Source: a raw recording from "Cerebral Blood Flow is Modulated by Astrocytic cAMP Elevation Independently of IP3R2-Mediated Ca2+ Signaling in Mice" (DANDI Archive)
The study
Astrocytes wrap the brain's blood vessels. The authors ask whether raising astrocyte cAMP changes vessel diameter, and whether calcium release through the IP3 receptor IP3R2 is needed. bPAC, a bacterial enzyme that makes cAMP under blue light, was expressed in mouse cortical astrocytes by AAV.

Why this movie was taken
It is one of many recordings comparing mice with and without IP3R2; this is an awake wild-type male, 15 weeks old, given a 1 s blue-light pulse at 14.2-15.2 s. Somatosensory cortex is viewed from above with a one-photon macroscope. Albumin-mScarlet labels blood plasma, so surface vessels are bright. Left: fluorescence. Right: smoothed change from the first 14 s (grey none, white brighter, black dimmer; ±5%). Bright lines along both walls mean widening, dark lines narrowing; one bright and one dark wall means movement. The excerpt covers 0-89.4 s in 150 frames, each averaging three raw frames (about 0.6 s). Sideways shifts were corrected and broad brightness changes divided out. Light leak can dim all vessels during the pulse; bleaching background can slowly brighten them. Scale not recorded; the recording may be uneventful.

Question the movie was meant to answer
Does the diameter of surface vessels change after the light pulse, and if so in which direction, when and where?

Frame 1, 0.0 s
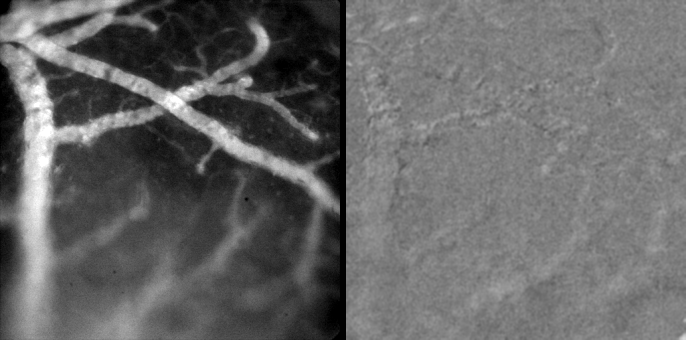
The brain's surface vessels are at rest here, before any light, and carry plasma filled with albumin-mScarlet. A broad trunk is joined by a side branch that passes beneath a long, even-calibre vessel, while finer branches end abruptly, probably where they dive into cortex. That crossing and even calibre suggest an artery running over a vein and its tributary, but plasma label alone cannot settle this.

Arterial diameter is set by smooth muscle, which holds a partly contracted tone. Just beneath the pia and around penetrating vessels, astrocyte processes and endfeet lie close to this muscle and can release signals such as K+, prostaglandins and adenosine that change its tone. The astrocytes themselves are unlabelled here. Blue light will make their bPAC produce cAMP, testing whether this alone shifts diameter. This mouse retains IP3R2, so calcium release from astrocyte stores remains available.

The difference map is nearly flat, so calibre is close to its baseline average. Along the side branch, one wall is faintly brighter with darker patches opposite, and the trunk carries mottled texture. This fits slight tissue movement and uneven red-cell flow in an awake mouse better than widening, though small spontaneous vasomotion is possible. Any later response must exceed this fluctuation.

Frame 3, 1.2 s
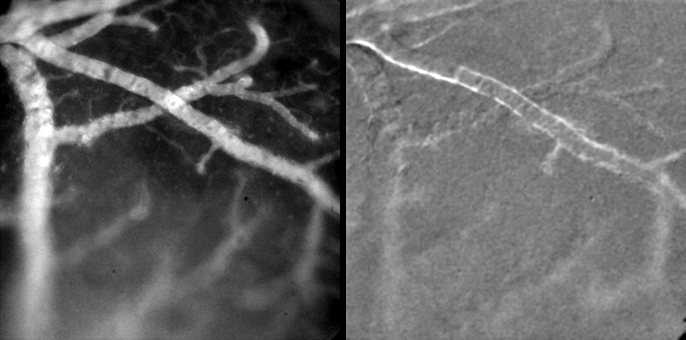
The long crossing vessel widens spontaneously within about a second, by 6-7% of its width, 13 s before the light pulse, so light-driven cAMP cannot be the cause. Faint bright segments appear first, on opposite walls of different stretches; by 1.2 s both walls are bright from just upstream of the crossing onward. Nearest its origin only one wall brightens strongly, with no matching dark wall, suggesting lopsided widening, perhaps with a little sideways movement.

The vein-like side branch beneath barely changes, while the crossing vessel's offshoots brighten too. This strengthens the artery identification: its muscular wall can relax actively, whereas veins usually change little this quickly. The smooth muscle is probably losing tone as its calcium falls, through spontaneous vasomotion or a brief bout of arousal or movement. Behaviour is not recorded, but the tissue beside the artery jolts slightly at 0.6 s, a little more than the swelling alone would push it, which favours movement. The cross-bars between the walls may reflect shifting bands along the artery.

Baseline tone is therefore not steady, and any response to light must stand out from swings like this.

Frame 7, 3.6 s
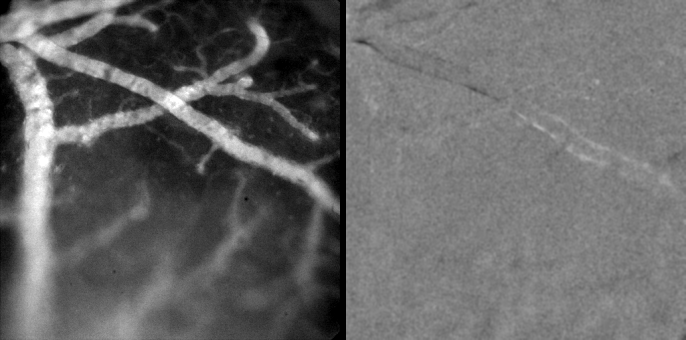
The artery regains tone and narrows over about 2.4 s, ending the spontaneous dilation. Its bright wall lines fade steadily along the whole length, and its offshoots fade with them. Recovery is uneven. By 3.6 s the stretch nearest its origin has a dark wall, slightly narrower than its 14 s average, while the stretch beyond the crossing keeps two faint bright walls and is still slightly wide. Because that average includes the dilation, the dark wall need not mean constriction below true rest.

The wall that brightened alone near the origin is the one that now darkens, with no bright wall opposite. This favours one-sided widening and narrowing over sideways movement, perhaps because the other wall is more firmly held.

Smooth muscle is probably contracting again as its calcium rises, with downstream segments lagging. The vein-like trunk and side branch show no matching wall lines, only a fading haze. A seconds-long swing like this fits vasomotion or passing arousal, still without light.

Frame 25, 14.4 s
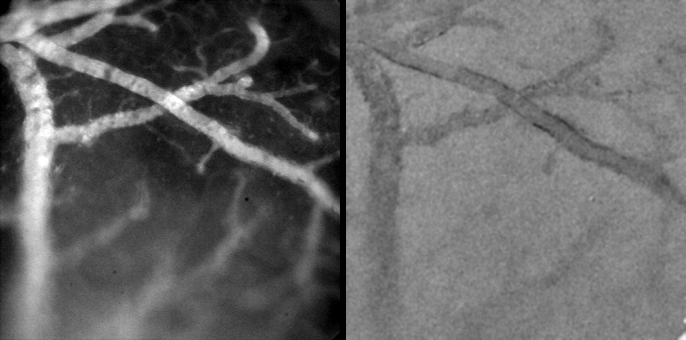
The artery contracts past its dilation and then fluctuates around a slightly narrowed calibre, all before the light. By 5.4-7.2 s dark lines run along both walls of much of its upstream half, so this is true narrowing relative to the 14 s average. The narrowing, 3-4% at its deepest, reaches the stretch beyond the crossing and a short offshoot. The upstream half recovers first, turning slightly wide at 12.0 s while the downstream walls stay dark. By 13.2-13.8 s the whole artery is narrow again, more so downstream, so it meets the light 2-3% below its 14 s average. Smooth-muscle tone therefore seems to change segment by segment, probably as vasomotion or as rebound after arousal. The veins show no comparable wall lines.

At 14.4 s the pulse has been on for only about 0.2 s. Trunk, side branch and artery all dim across their whole width at once, as light leak would cause, so this is neither constriction nor plasma loss. The artery's darker wall lines suggest it is still slightly narrow, but this continues the earlier state. It is probably too soon for astrocyte cAMP to have changed muscle tone, and any later widening will start from this narrowed state.

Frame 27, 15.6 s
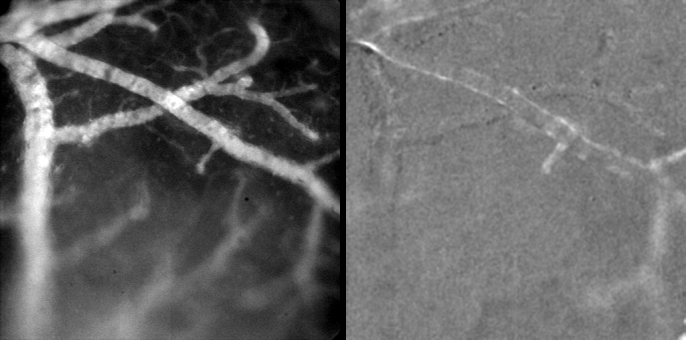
The artery switches from narrowed to widened between 15.0 and 15.6 s, as the pulse ends. Its mean width jumps by about 5%, from just below to just above its 14 s average, along the whole visible length and as steeply as in the spontaneous dilation at 1.2 s. Bright lines run along both walls near the crossing, but mainly along one wall toward the origin and farther downstream. With no strong matching dark wall, this again favours lopsided widening over movement. The general dimming has cleared, and the trunk and vein-like side branch show no comparable wall lines.

The short offshoot and a blurred, deeper branch near the artery's far end brighten too, and may have begun by 15.0 s, though that first change is barely above noise. A branch-first start would fit relaxation spreading to the parent artery, as in awake mice after sensory stimulation (PMC7481125).

The timing suggests a response to the pulse: in other recordings of this set, including one mouse without IP3R2, arteries also widen at this moment. Astrocyte cAMP could be relaxing the smooth muscle, but all of these mice carry bPAC. Light delivered to cortex can also excite visual cortex through the eye in mice without opsins (PMC11543908), so arousal, a direct effect of light, or chance vasomotion remain possible.

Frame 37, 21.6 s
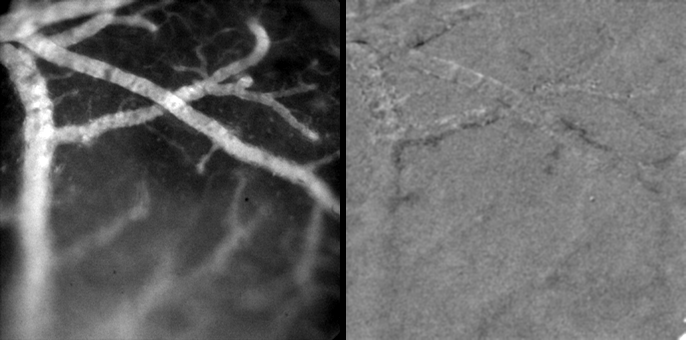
The artery stays wider than before the light, sags, relaxes again and then rapidly regains tone. It is about 4% above its 14 s average at 16.2 s, 1% above at 18.0 s, and 5% above at 20.4 s. The short offshoot and deep branch fade first, by 16.8-17.4 s. By 19.8-20.4 s both walls brighten from near the origin past the crossing, with the branches brightening more weakly, so branches need not respond most. By 21.6 s the artery is back at its average: the offshoot and one wall beyond the crossing are dark, while the upstream stretch keeps only a faint bright wall.

The vein-like side branch now has one bright and one dark wall, showing tissue movement. Movement alone cannot explain the artery's earlier paired bright walls, but it makes the final apparent narrowing less certain.

Smooth-muscle calcium probably fell, partly recovered and fell again. The artery never returned to its narrowed pre-pulse calibre in between, so this is about 6 s of raised calibre with two peaks. Both peaks are smaller than the dilation at 1.2 s, so vasomotion or arousal could make them, but the abrupt onset at the pulse keeps a light-driven relaxation plausible. A slower response remains possible.

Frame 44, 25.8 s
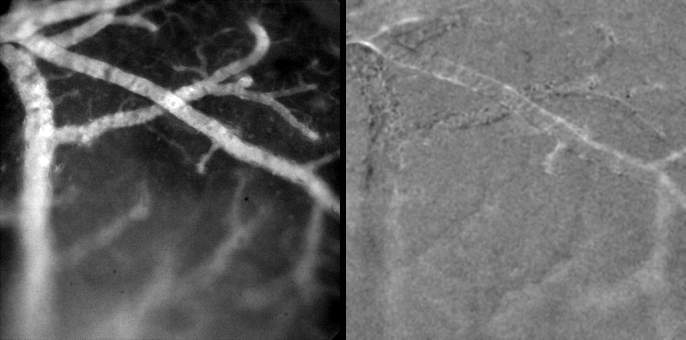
The artery returns to its 14 s average, then makes two small dilations. The short offshoot brightens briefly at 22.2 s, while the artery is near neutral or slightly narrow until 23.4 s. At 24.0 s the upstream walls, offshoot and blurred deep branch brighten together, and the artery is about 2% wide. It is neutral again by 25.2 s, while the deep branch stays faintly bright. By 25.8 s the artery has widened by 2-3% from its origin to its far end, along with its branches, still less than at 16.2 or 20.4 s. The trunk has one dark and one faintly bright side, and the tissue beside the crossing jolts, but no venous dilation matches.

Smooth muscle is probably relaxing briefly and together along the tree. Whole-artery swings within 0.6 s are faster than typical vasomotion (about 0.1 Hz). Pressure changes from breathing or heartbeat, undersampled here, could stretch the wall, although averaging within each frame should blunt them. The tissue jolt makes a brief body movement another candidate. A lasting widening would favour cAMP.

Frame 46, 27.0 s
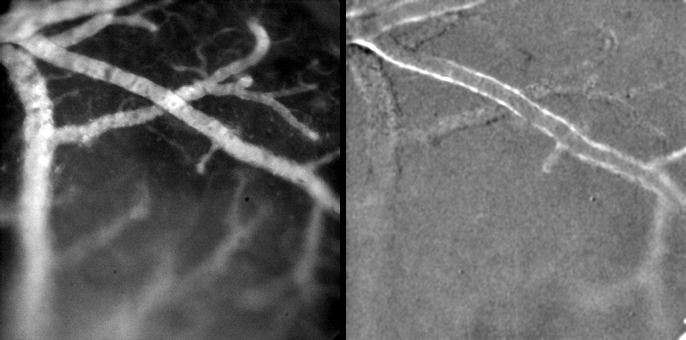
The artery keeps relaxing and now dilates along its whole visible length, about 12 s after the pulse. Its faint wall lines at 25.8 s become strong and nearly continuous by 26.4 s, then strengthen a little more by 27.0 s. Toward the origin one wall still dominates, as in earlier lopsided widenings. A neighbouring vessel near the origin gains paired bright walls, so it is probably arterial too, and the far-end and deep branches stay bright.

The vein-like side branch and upper trunk have a dark wall opposite a faintly brighter side, which fits a slight shift, perhaps pushed by the swelling artery, rather than venous dilation.

Growth across three successive frames makes pressure pulses a weaker explanation here. Smooth muscle is probably losing tone over a wide territory, with endothelial conduction or shared input coordinating it. Delayed astrocyte cAMP signalling could do this, but so could an arousal bout; how long it lasts will matter.

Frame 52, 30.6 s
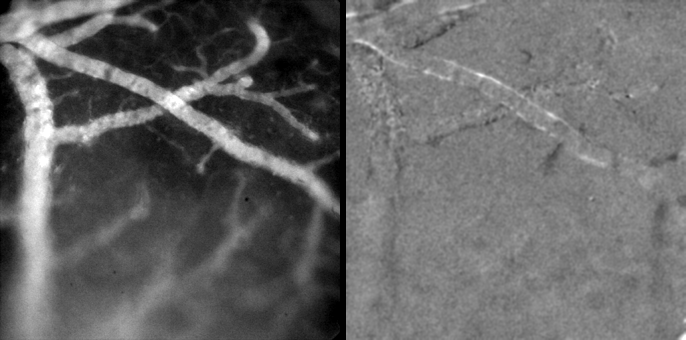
The artery keeps widening to a peak at 28.8 s, about 13% above its 14 s average, then rapidly regains tone, with its branches leading. Bright walls along its whole length strengthen to 28.8 s and weaken slightly at 29.4 s; by 30.6 s only 2-3% of the widening is left. The short offshoot and deep branch lose their brightness by 30.0 s; by 30.6 s both, and the far-end branch, are narrower than their 14 s average, while the parent artery near the crossing remains slightly wide.

Small branches may contract sooner because dilation upstream raises their pressure, triggering a myogenic response, though local vasomotion could do the same. Paired bright and dark edges on the vein-like branches show nearby tissue shifting by a few hundredths of the artery's width as it swells, probably pushed by it.

The 3 s climb makes heartbeat or breathing pulses unlikely, and the peak is about twice the pre-light dilation. Yet a dilation that lasts about 5 s and collapses in under 2 s, with branches overshooting, argues against a steady cAMP-driven relaxation. A movement or arousal bout, or vasomotion amplified by cAMP, fits better.

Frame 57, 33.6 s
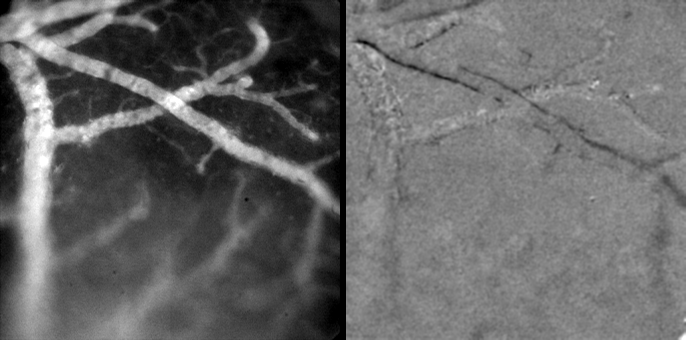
The artery loses its remaining dilation and contracts below its 14 s average, about 16-18 s after the pulse. Its bright walls persist at 31.2 s, but by 31.8 s one wall is dark toward the origin and parts of the downstream stretch are dark too. It partly re-widens by 33.0 s, when the short offshoot even brightens faintly, then narrows most strongly by 33.6 s, from the origin to the far end and its branch.

Near the crossing both walls are dark. Toward the origin the wall that had brightened now darkens, without a bright partner, so narrowing explains this better than movement. The vein-like side branch instead brightens slightly across its width, perhaps because red-cell content or focus changed.

Smooth muscle has probably overshot as its tone returned, as after the pre-light dilation, while the 0.6 s reversal may be an undersampled pressure pulse. This argues further against sustained cAMP-driven relaxation, though a biphasic response remains possible.

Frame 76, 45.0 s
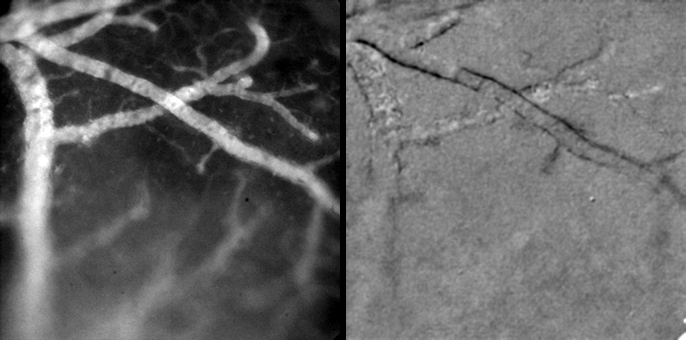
The artery stays slightly constricted and contracts further in brief bouts, without clearly dilating. It narrows to about 5% below its 14 s average at 34.2 s, nearly recovers at 35.4 s, and narrows again around 36.0, 37.8 and 40.2 s. Between these, at 39.0 and 41.4 s, the dark walls fade and the short offshoot even looks slightly wide. At 43.2 s both walls are dark along most of its length; they ease a little, then darken again at 45.0 s, with the offshoot now dark too.

The darker wall changes sides at a cross-bar before the crossing, without a bright wall opposite, so narrowing with uneven anchoring explains this better than movement. The vein-like branch keeps a dark edge beside a brighter interior, suggesting slow drift instead.

Calling this a brief overshoot at 33.6 s now looks incomplete. Many contractions come about 2.5 s apart and involve branches and artery together, so smooth muscle may be cycling quickly around a higher tone, or an undersampled breathing or pressure rhythm may ride on it. The underlying narrowing is little more than the roughly 2% seen before light, so much of it reflects a baseline raised by the early dilation. Calming after arousal could add the rest; a slow cAMP-linked constriction is not needed but not excluded.

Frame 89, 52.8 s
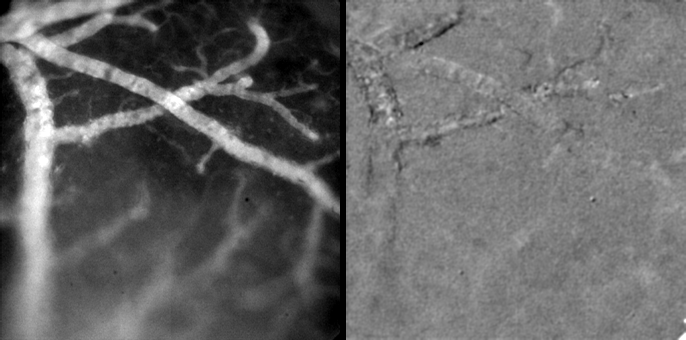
The artery releases most of its constriction and returns near its 14 s average calibre by about 38 s after the pulse. The narrowing falls from about 5% to 2% within 1.2 s of 45.0 s, lingers faintly to 50.4 s, then deepens again slightly at 51.6 s, mainly from the origin to just past the crossing. By 52.8 s the dark walls have almost gone, and the offshoot and far end brighten faintly. The upstream stretch has one bright wall, but its opposite wall is still faintly dark, so a small shift is as likely as renewed dilation.

Smooth muscle has probably lost its extra tone, with one brief contraction on the way. This further weakens the case for a slow cAMP-linked constriction, since the deep narrowings were short-lived and the lingering part resembles the calibre just before light; vasomotion or changing arousal fits better. The vein-like branch's dark edge beside its bright interior persists as the artery recovers, supporting slow tissue drift. The upper neighbour near the origin recovers with the artery, as an artery would, while the vein-like vessel between them keeps its dark edge.

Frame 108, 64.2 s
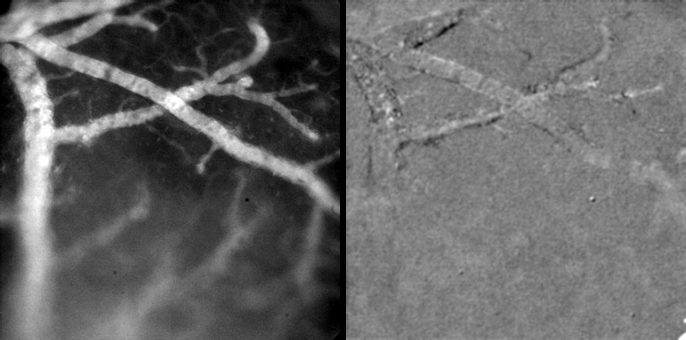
The artery dilates briefly three times and narrows in between, ending near its 14 s average. It is about 3% wide at 54.0 s, with its far end and offshoot brightening too, and neutral or slightly narrow by 55.2 s. At 57.0-57.6 s both walls are dark and it is about 3% narrow. The offshoot is already bright at 58.2 s, and by 58.8 s the artery is 3-4% wide from upstream of the crossing to the far end. The wall toward the origin is dark by 60.0 s; a weaker dilation follows at 61.2 s, and both walls are dark around and beyond the crossing at 62.4 s before nearly clearing by 64.2 s.

Smooth muscle is probably still losing and regaining tone in a coordinated way, through vasomotion or arousal. These late dilations are brief and only about a quarter the size of the one at 26-30 s, so they show unsteady tone without matching that response; lingering cAMP could still amplify such swings.

Near the origin, a faintly bright wall now faces the dark one, so slow drift contributes to the lopsidedness more than I allowed earlier. The vein-like vessels keep their edge pattern and show no matching dilation.

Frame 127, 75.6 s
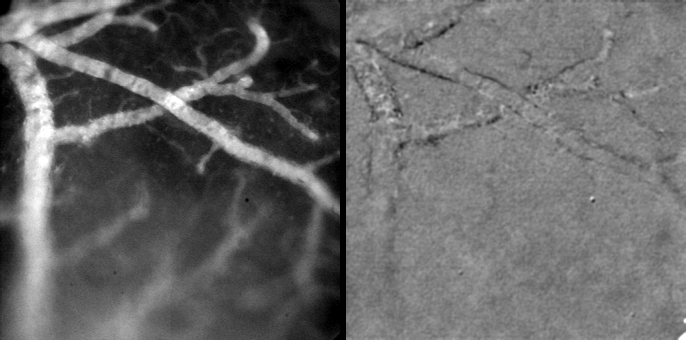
The artery hovers near its 14 s average with repeated small contractions, the deepest at 75.0-75.6 s, about a minute after the pulse. It is about 2% narrow around 66.0-67.2 s, recovers by 69.6 s, and widens briefly by about 2% along nearly its whole length at 70.2 s, when the offshoot brightens too. Narrowing resumes upstream by 71.4 s, while the downstream stretch stays close to its average until 74.4 s; by 75.0 s the whole artery is about 3% narrow. In the contractions one wall darkens toward the origin and the opposite wall past the cross-bar.

Smooth muscle is probably still cycling in tone, so these late contractions need no light-specific cause. The switch of dark wall at the same cross-bar as at 45.0 s favours fixed, uneven anchoring, although drift still adds to the upstream asymmetry.

The offshoot brightens at 68.4, 69.6-70.2 and 73.8-74.4 s and darkens between. It follows the same quick rhythm as the artery, slightly ahead of it and with larger relative swings, so it need not be relaxing independently. The vein-like branch keeps its drift pattern.

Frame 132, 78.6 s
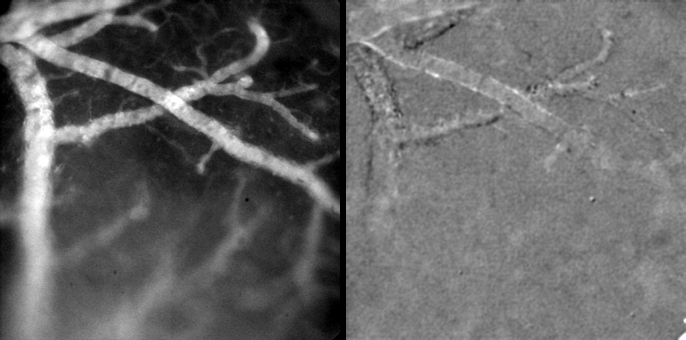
The artery contracts to its narrowest point of this stretch, about 4% below its 14 s average, then swings to slight dilation within about 2 s, roughly 63 s after the pulse. Its dark walls ease at 76.2 s, deepen by 76.8 s when the short offshoot also narrows, and nearly vanish by 78.0 s. The offshoot brightens first, then by 78.6 s the artery brightens from its origin to past the crossing. Its interior brightens too, as a deeper plasma column would. Farther downstream, one wall is still faintly dark, so relaxation has not reached the far end.

The walls that now brighten, switching sides at the cross-bar, are those that darkened before, strengthening the case for uneven anchoring. Smooth muscle is probably releasing tone quickly, with arousal or vasomotion likelier than the distant pulse.

The upper neighbour at the origin gains a bright edge with the artery, while the vessel between them keeps its dark edge, which again fits an arterial neighbour and a vein between.

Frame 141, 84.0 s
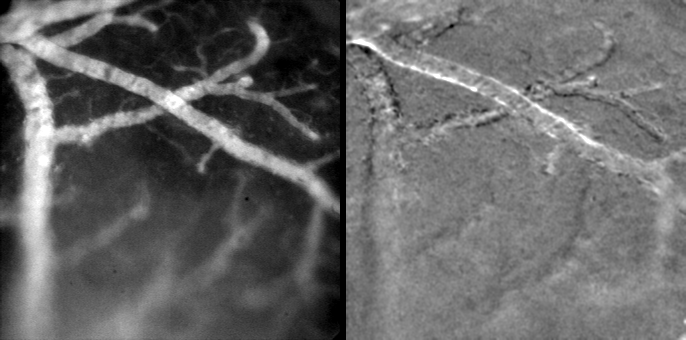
The artery keeps dilating in pulses and is widening along nearly its whole length by 84.0 s, about 69 s after the pulse. It is about 3% wide at 79.2 s, when its walls, short offshoot and far-end branch brighten. The offshoot is neutral again by 80.4 s while the artery stays slightly wide, then the artery weakens by 82.2 s. The offshoot and blurred deep branch brighten together at 82.8 s, and the artery reaches about 6% by 84.0 s, some two-thirds of its width gain at 27.0 s and most marked upstream and around the crossing.

The tissue also moves: the veins beyond the crossing suddenly gain dark edges beside brighter ones, and the side branch's edge pattern changes. This shift is larger than the artery's swelling at this moment would explain from earlier frames, so it points to a separate jolt. It probably exaggerates the artery's lopsided walls, but its brighter interior and widened branches support real dilation. Slow drift alone therefore no longer explains the venous edges.

Smooth muscle is probably relaxing during a movement or arousal bout. In other awake mice, locomotion dilates small cortical arteries within seconds by about 16% (PMC7556878). No light is near, so cAMP is not needed here, though long-lasting cAMP effects remain possible.

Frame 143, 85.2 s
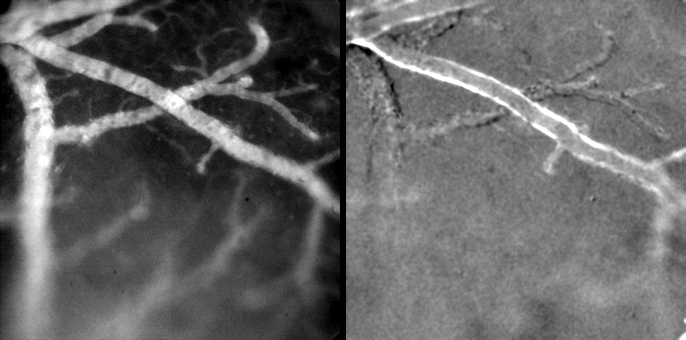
The artery relaxes further and reaches one of its widest states, about 13% above its 14 s average, some 70 s after the pulse. At 84.6 s the weaker wall around the crossing joins up, and by 85.2 s strong bright lines run along both walls around and beyond the crossing, while near the origin one wall still does most of the moving. The offshoot, far-end branch and blurred deep branch brighten too. The upper neighbour at the origin gains two bright walls, supporting its arterial identity, while the vessel between them keeps dark, vein-like edges.

The movement edges on the veins beyond the crossing ease as the artery widens, so displacement cannot drive this growth. The wall that leads is the same one in each stretch as at 27 s, so uneven anchoring remains a good explanation, with the artery probably pushing its more yielding side outward.

Smooth muscle is probably losing tone across connected arteries, through shared arousal-related input or conducted relaxation. This dilation matches the one at 26-30 s without any light, which weakens a light-specific reading of that one.

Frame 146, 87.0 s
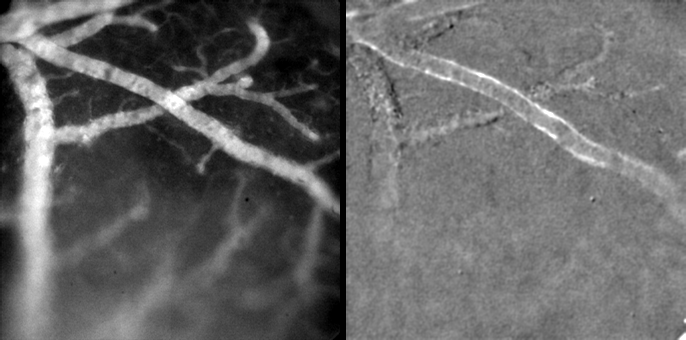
The artery holds its peak width until about 85.8 s, then regains tone, and its branches again recover slightly ahead. By 86.4 s the short offshoot and blurred deep branch have begun to fade while both artery walls are still bright. By 87.0 s these branches are near their 14 s average and the far-end branch has dimmed sharply. The artery keeps thinner bright walls around the crossing, still 7-10% wide there, but toward the far end it shows only a diffuse glow.

This repeats the branch-first recovery at 30 s, after a similar peak and rapid fall. Smooth muscle in small branches probably regains tone sooner, by a myogenic response or because the shared relaxing drive fades there first. A similar recovery 70 s after light suggests a general property of this arterial tree rather than a cAMP signature.

The veins beyond the crossing lose most of their dark edges, so the tissue is shifting back. The side branch shows no widening to match the artery.

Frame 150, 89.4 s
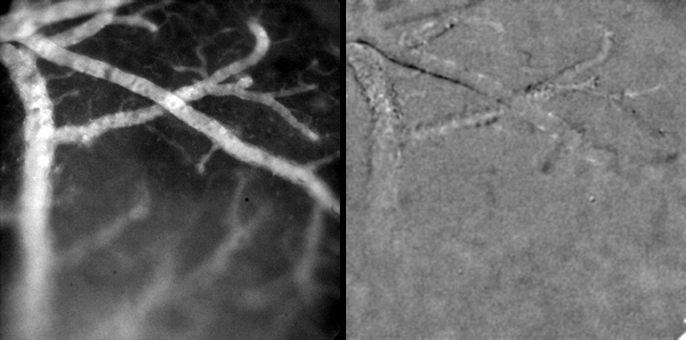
The artery gives up its late dilation and ends near its 14 s average, slightly narrowed toward the origin. Its wall lines weaken sharply by 87.6 s, pause at 88.2 s with about 3% of widening left, then fade. By 89.4 s one upstream wall is strongly dark, facing a faintly bright one, so narrowing probably combines with a slight shift, while traces of widening remain beyond the crossing.

The short offshoot is dark at 87.6 s, faintly bright at 88.2 s and dark again at 89.4 s. These reversals belong to the quick rhythm, about 2.5 s long, that the artery and its branches share. The offshoot tends to turn slightly before the artery, so the branch-first recovery is probably part of this lead and not special to large dilations.

The artery did dilate after light: abruptly but modestly at 15.6 s, and most strongly at 26-30 s. The strong dilation was matched at 85-86 s without light, and the one at 1.2 s was half as large. No sustained change follows the pulse, and veins show no matching dilation. The abrupt step is the part best timed to the light, but repeated trials and no-light or no-bPAC controls are needed to assign it to cAMP.

